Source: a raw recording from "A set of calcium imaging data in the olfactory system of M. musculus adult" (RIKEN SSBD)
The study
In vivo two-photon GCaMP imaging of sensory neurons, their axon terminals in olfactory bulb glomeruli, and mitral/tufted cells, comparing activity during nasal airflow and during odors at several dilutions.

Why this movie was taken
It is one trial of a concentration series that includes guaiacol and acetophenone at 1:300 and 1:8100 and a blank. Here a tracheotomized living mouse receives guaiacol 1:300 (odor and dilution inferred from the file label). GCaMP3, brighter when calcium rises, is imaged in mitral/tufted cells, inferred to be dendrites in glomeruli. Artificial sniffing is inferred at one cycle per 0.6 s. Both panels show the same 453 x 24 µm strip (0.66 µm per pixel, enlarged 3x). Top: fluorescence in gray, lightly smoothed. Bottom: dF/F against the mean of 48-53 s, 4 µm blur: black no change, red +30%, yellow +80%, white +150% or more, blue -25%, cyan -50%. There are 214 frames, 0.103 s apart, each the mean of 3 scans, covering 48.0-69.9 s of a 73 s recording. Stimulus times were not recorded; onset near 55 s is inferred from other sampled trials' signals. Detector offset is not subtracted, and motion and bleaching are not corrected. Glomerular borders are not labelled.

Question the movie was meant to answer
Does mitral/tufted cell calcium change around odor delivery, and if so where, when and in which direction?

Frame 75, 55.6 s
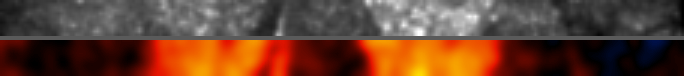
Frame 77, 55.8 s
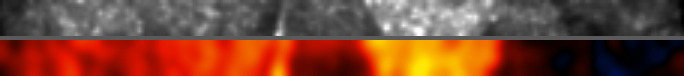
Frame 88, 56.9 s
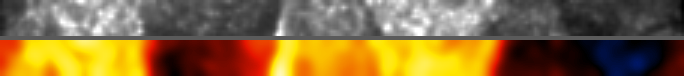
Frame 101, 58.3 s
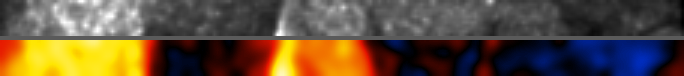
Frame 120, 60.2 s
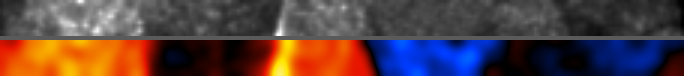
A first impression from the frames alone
One glomerular output flips from strong excitation to long suppression without rhythm while odor-excited neighbours stay high. Seen: this mitral/tufted tuft peaks near 95% above its mean at about 56.2 s, is at baseline by 58.3-58.6 s, and then holds 20-27% below until about 68.0 s with almost no 0.6 s cycling. The far-left tuft and the tuft beside the gap stay excited throughout. Established: odor can excite or suppress mitral/tufted cells, and suppressed calcium can accompany reduced glutamate. Inference: losing both the mean and the sniff modulation points to loss of airflow-driven input (sensory axon shutdown, desensitization or presynaptic inhibition) or to strong tonic inhibition. A sign reversal within one stimulus is not a simple concentration or adaptation effect, because adaptation alone should stop at baseline.

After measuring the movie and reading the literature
Odor-excited glomerulus falls silent and loses sniff rhythm
In one trial in one mouse given strong guaiacol, the output dendrites of one odor-processing unit brightened for about 3 s, then dropped well below their resting level and almost stopped following the artificial sniffs for about 9 s, while the five neighbouring units measured kept a sniff rhythm.

The cause is untested: these movies show neither sensory axons nor glutamate, and guaiacol 1:300 was available once. What is seen is one tuft of six, in one trial of one mouse.

Before odor, the brightest tuft of mitral/tufted dendrites swings about 18% either side of its mean with each 0.6 s artificial sniff. With guaiacol it peaks at +97% on the movie's scale at 56.2 s, is back at its mean by 58.6 s, and then holds 20-26% below. The rhythm fades between 57.6 and 59.4 s and stays near 1%; all 24 sub-blocks of the tuft agree. An added 2% rhythm is recovered. From 68.15 s rhythm and fluorescence return at the original phase. All five neighbours keep a rhythm, though the adjacent one loses about half. Focus, motion, averaging and excerpting do not explain the change, but full recovery lies outside the excerpt.

The first reader's proposal, lost airflow-driven input or strong inhibition, fits. Its argument that adaptation should stop at baseline does not follow, because baseline itself includes calcium left by each sniff. Using the decay seen when acetophenone silences this tuft (0.41-0.49 s), ending the input predicts a floor 45-53% below the mean in linearised units; about 40-43% is observed. Two measurements limit this. The tuft's slower decay with guaiacol would predict a far deeper floor, unless input was still fading. And acetophenone 1:300 takes the tuft lower (56%), so some unrhythmic signal probably remains with guaiacol.

Other trials cut both ways. The same tuft does not reverse in any of the four other movies. It keeps its rhythm at guaiacol 1:8100 and in the blank, which also excites it, so part of the early rise may come from valve or residual odor. Both acetophenone dilutions silence it with no excitation first, which sensory adaptation alone does not explain. Another tuft shows the excitation-then-silence sequence in both acetophenone movies. About 3 of 11 strongly excited tuft-trials reverse this way; 8 do not.

The record has no paper text and the probable source could not be opened; the label suggests the series may be plotted there. The nearest paper read, PMC8059884, already reports biphasic and suppressive glomerular signals, concentration-dependent adaptation and reduced glutamate with suppressed calcium. PMC13116878 shows airflow supports resting activity. What is left is a clear single-trial example in which a resting sniff rhythm and the mean disappear and return together in one glomerulus.

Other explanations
1. Tonic or lateral bulbar inhibition of mitral/tufted or external tufted cells, about 33%. For: silencing without excitation in 2 of 2 acetophenone trials; active neighbours; adjacent E also loses half its rhythm. Against: depth does not require it; PMC8059884 finds suppressed M/T calcium usually accompanies reduced glutamate. Not excluded. Pure GABA-B presynaptic inhibition is less likely: suppression persisted under CGP35348 in PMC8578712.
2. Valve, flow or residual odor, about 6%. For: the blank also excites D at 55.4 s (peak +74% gray), so part of the early rise may not be guaiacol. Against: the blank keeps its rhythm and does not go silent.
3. Indicator nonlinearity or floor hiding a remaining rhythm, about 4% as the whole cause. For: GCaMP responds less than proportionally at low calcium (established), so rhythm loss may be exaggerated. Against: D falls further with acetophenone (-37% vs -26% colour), so the floor was probably not reached, though scaling differs between movies.
4. Focus shift, drift or bleaching, about 2%. Against: checks. No reference fluorophore, so not formally excluded.

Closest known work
NEAREST: PMC8059884 (passages read). Same: glomerular glutamate onto mitral/tufted cells shows pure suppression (7.2%) and biphasic responses (3.5% of significant pairs), more adaptation at higher concentration, odor-specific lack of respiratory coupling; suppressed M/T calcium usually comes with glutamate below baseline, attributed to sensory adaptation, receptor inhibition or lost external tufted drive. Left as new: only that a resting sniff rhythm under artificial sniffing disappears and returns together with the mean in one tuft; the passages read do not describe this.
PMC8578712 (passages read): M/T suppression persists under GABA-B block and is abolished by APV+NBQX. Differs: no resting rhythm loss described.
PMC13116878 (passages read): resting glomerular activity partly airflow-driven. Differs: awake mice, another indicator, no reversal.
PMC6597857 (passages read): artificial inhalation; suppression rare at 0.25 Hz. Differs: single-inhalation responses.
PMC7335155 (passages read): antagonism and inhibitory responses in sensory neurons. Differs: inputs, mixtures.
PMC11908152 (passages read): non-monotonic M/T glomeruli. Differs: across concentrations; authors say not rapid adaptation.
PMC4585128 (search opening only): habituation after 30 s odor; title attributes it to reduced peripheral input.
PMC6666444, Lecoq 2009: not in the open collection.

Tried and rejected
- Focus, drift, saturation, duplicates: rejected as cause.
- Cancellation of opposite phases inside the region: rejected, 24 of 24 blocks lose rhythm.
- Global loss of airflow: rejected, 5 of 5 neighbours rhythmic.
- "Adaptation should stop at baseline": does not follow where baseline is sniff-driven.
- "Complete" input loss: not kept; floors differ between odors and the guaiacol decay is slower.
- Deconvolved input: not used as evidence, because it assumes the floor it would test.
- Absolute F0 between movies: not used (colour/gray slope 0.58-0.69).
- Dose test: impossible, one trial per dilution.
- PROCESSING: 3-scan averaging (0.103 s) slightly reduces a 0.6 s rhythm equally at all times; fixed smoothing, gamma and display cannot switch it off in one tuft mid-movie. The unsubtracted offset shrinks percentages. The excerpt ends at 69.9 s and hides full recovery.
- One registration call failed in a check and was redone in a check.

